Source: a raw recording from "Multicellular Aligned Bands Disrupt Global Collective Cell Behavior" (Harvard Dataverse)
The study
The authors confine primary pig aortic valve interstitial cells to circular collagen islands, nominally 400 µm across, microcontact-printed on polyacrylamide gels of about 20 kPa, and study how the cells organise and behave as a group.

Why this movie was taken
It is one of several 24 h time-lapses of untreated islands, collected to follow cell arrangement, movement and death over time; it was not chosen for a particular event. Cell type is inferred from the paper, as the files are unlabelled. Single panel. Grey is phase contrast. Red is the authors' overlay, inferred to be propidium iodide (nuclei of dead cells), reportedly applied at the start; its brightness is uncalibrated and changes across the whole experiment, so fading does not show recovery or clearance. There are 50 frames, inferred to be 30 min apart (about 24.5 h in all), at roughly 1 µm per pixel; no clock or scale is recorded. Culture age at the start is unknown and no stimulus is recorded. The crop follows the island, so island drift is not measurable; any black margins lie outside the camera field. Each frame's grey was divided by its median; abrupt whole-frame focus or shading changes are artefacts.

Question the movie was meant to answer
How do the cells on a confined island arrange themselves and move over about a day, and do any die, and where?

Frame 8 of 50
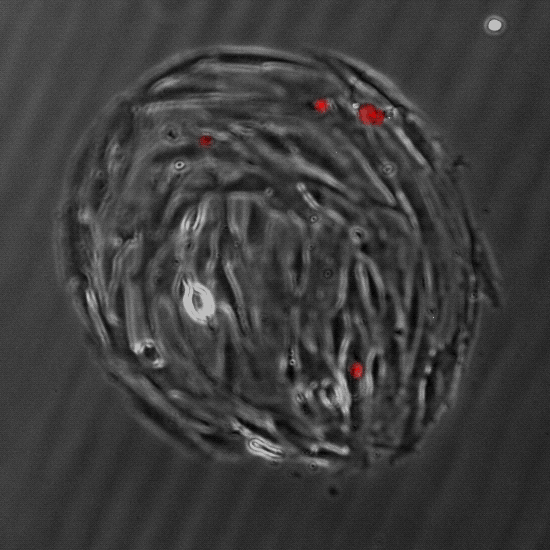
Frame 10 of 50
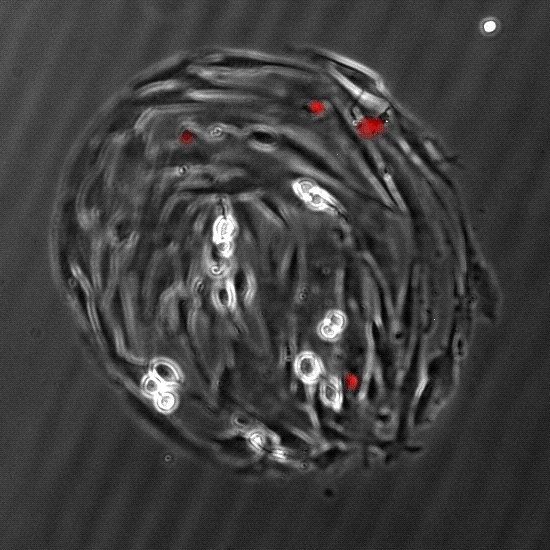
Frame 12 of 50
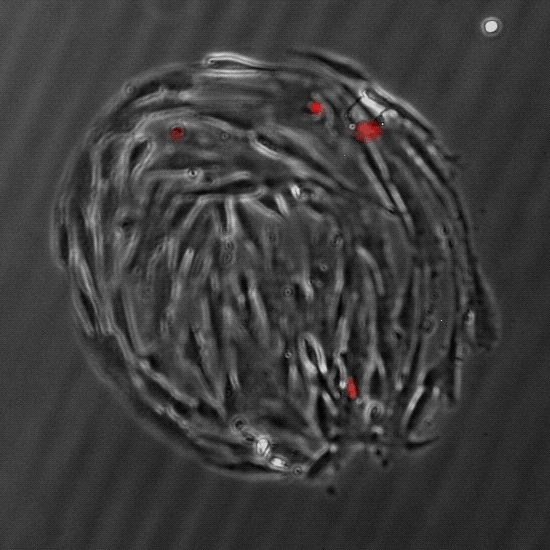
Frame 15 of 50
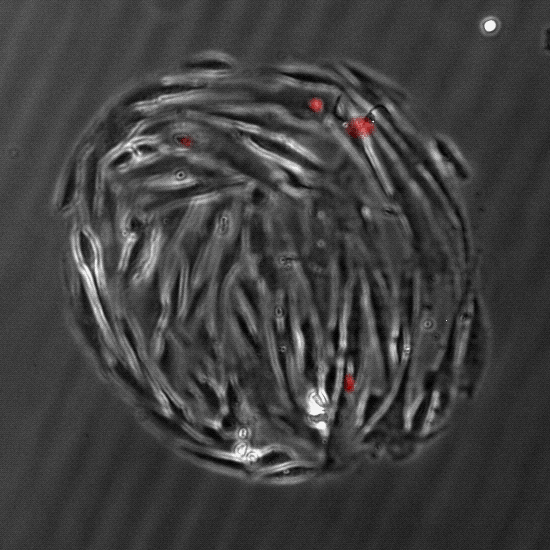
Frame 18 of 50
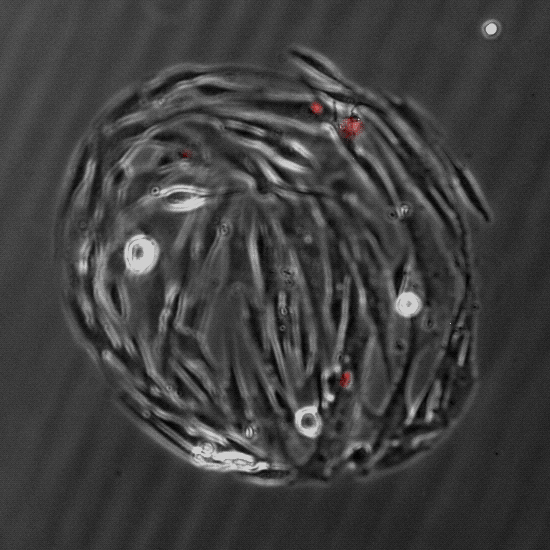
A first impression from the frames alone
Two opposed orientation defects: the lower one stays pinned for a day while the upper one shifts left. Seen: after about frame 8, steep interior cells end against transverse cells above and converge on the rim bundles below. The lower mismatch stays in nearly the same place from frame 1 to 50 despite cell turnover and edge opening. The upper junction is near the middle of the arc in frames 8-18 and lies further left, as a fountain-like turn, from about frame 30. Established: a nematic layer aligned with the edge of a disc must carry total charge +1, often as two +1/2 defects. Inference: the pattern may be a two-defect state with one mobile and one pinned defect. A local print or gel flaw, or a few persistent cells, could do the pinning.

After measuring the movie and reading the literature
Two alignment faults: one drifts, other wanders locally
On a round island of spindle-shaped valve cells the alignment pattern has two comet-shaped faults on opposite sides, as in other confined spindle cells; over about a day the upper one shifts by about 70 µm, and the lower one stays in one part of the rim but wanders along it and is not held at one point.

The cells lie parallel to the rim and run as a steep band through the interior. Where these directions clash there are faults, which I located in every frame by the winding of cell direction. The code recovers synthetic faults and finds none in a uniform texture.

The first reader was right that there are two faults, and both are +1/2: exactly two, with no -1/2, in 44 of 50 frames at the main smoothing, though 17 to 40 at others. They are there from frame 1. In five frames the lower one is not found. That is probably a detection limit, since a 40-px gap cut in a synthetic rim hid a known fault in 5 of 5 trials.

The upper fault moves 72 µm between the first and last ten frames, from 0.26 to 0.55 of the radius. Drift of the crop does not explain it. Nearly all of it falls within frames 1-25, when focus is poorer.

The lower fault is not pinned in the strict sense. Its net shift is 10-20 µm, but it ranges over 75-90 µm along the rim. It moves more than the upper one at short intervals and in the second half. Part of this is localisation error, but only part: methods typically disagree by 6 µm. Cells there round up, rearrange, open a gap and close it.

Both scorable sisters carry the same pair (48/50 and 38/50 frames); a third movie was unreadable. In both, one fault also shifts more than the other. That is no proof of pinning, because two wandering points rarely move equally. In this island the inequality has P about 0.12.

The cause is untested. Mutual repulsion of the faults, and repulsion from the rim, would carry a too-central fault outward. The calculated elastic energy does fall more than in most random walks (P about 0.04). But outward drift (P about 0.16) and separation (about 0.13) do not stand out, neither sister's energy fall does, and the final radii differ from the predicted 0.67. I hold elastic relaxation at about 50%, with undirected wandering the main rival.

Two +1/2 defects in discs of spindle cells, and relaxation of asymmetric pairs in calculation, are known (PMC8767198). Stationary +1/2 defects are known in myoblast sheets (PMC10019763). The source paper could not be opened. What remains new is the cell type and three trajectories.

The grey images are normalised per frame and cropped to the island. Brightness scaling should not create winding, and centring barely changes the result.

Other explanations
Unequal random wandering with no directed cause (35%). Step-shuffled nulls: displacement ratio 3.9 has P about 0.12 (0.11-0.26); upper shift P about 0.29; lower's small net shift P about 0.04 (0.02-0.12), 0.077 in the first version. Sisters: 11-2 ratio P 0.02, quiet defect 0.015 (0.006-0.049); 12-2 0.23 and 0.18. So 1 of 3 islands shows a quiet defect clearly below chance, and it is not this one. Tests are post hoc and ignore localisation noise.
Local anchor at the lower site, print or gel flaw, persistent cells, or cell-made matrix (10%). For: small net shift, displacement levelling off, recurring rim gap. Against: wanders 75-90 µm along the rim, local cells rearrange, and confinement near a rim can itself limit spread. Collagen, matrix and traction images needed; none available.
Contractile self-propulsion of the defect or cell flow (5%): not measured.
Artefact: under 3% for the two-defect state. For the size of the upper shift, the first-half focus is a caveat. The lower defect's disappearance is probably a detection limit, not a real exit: a synthetic 40-px rim gap hides it every time.

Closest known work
Nearest, PMC8767198 (opened): reviews Duclos et al. 2017 (not opened), in which spindle-shaped cells in small discs had only two +1/2 defects at positions predicted by elastic theory (0.669 R), and computes asymmetric pairs relaxing to 0.669 R on opposite sides, with final orientation set by the start. Same: charge, number, geometry. Differs: here valve cells on ~20 kPa gel, time courses of three islands, and unequal radii. Left as new: only the cell type and these trajectories.
PMC10019763 (opened passages): myoblast sheets with mobile and stationary +1/2 defects (<10 µm/h), linked to secreted matrix and bilayering. Same: +1/2 defects of differing mobility. Differs: unconfined; no matrix or bilayer measured here.
PMC8478414 (opened passages): fibroblasts on circular patterns, 3T3 cells circumferential; half-integer defects called a general observation. Differs: no pair tracking in the passages read.
PMC10372565 (abstract only, not opened): fibroblasts on ridges imposing +1 and -1 defects. Differs: substrate-imposed.

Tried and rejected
Defects formed at about frame 8: rejected, both in frame 1. Crop drift as cause of the upper shift: rejected, raw and centred agree. Focus step at frame 26 as cause: not supported, the shift is spread over frames 1-25, though nearly all of it lies in the poorer-focus half. Lower defect strictly pinned: rejected; loosely confined: possible. Lower defect leaving through the edge: not shown, since a synthetic gap hides it too. Relaxation to 0.669 R as a rule: rejected by 11-2. Radial drift as proof of elastic relaxation: failed its null. Island 1-1 as replicate: unusable.

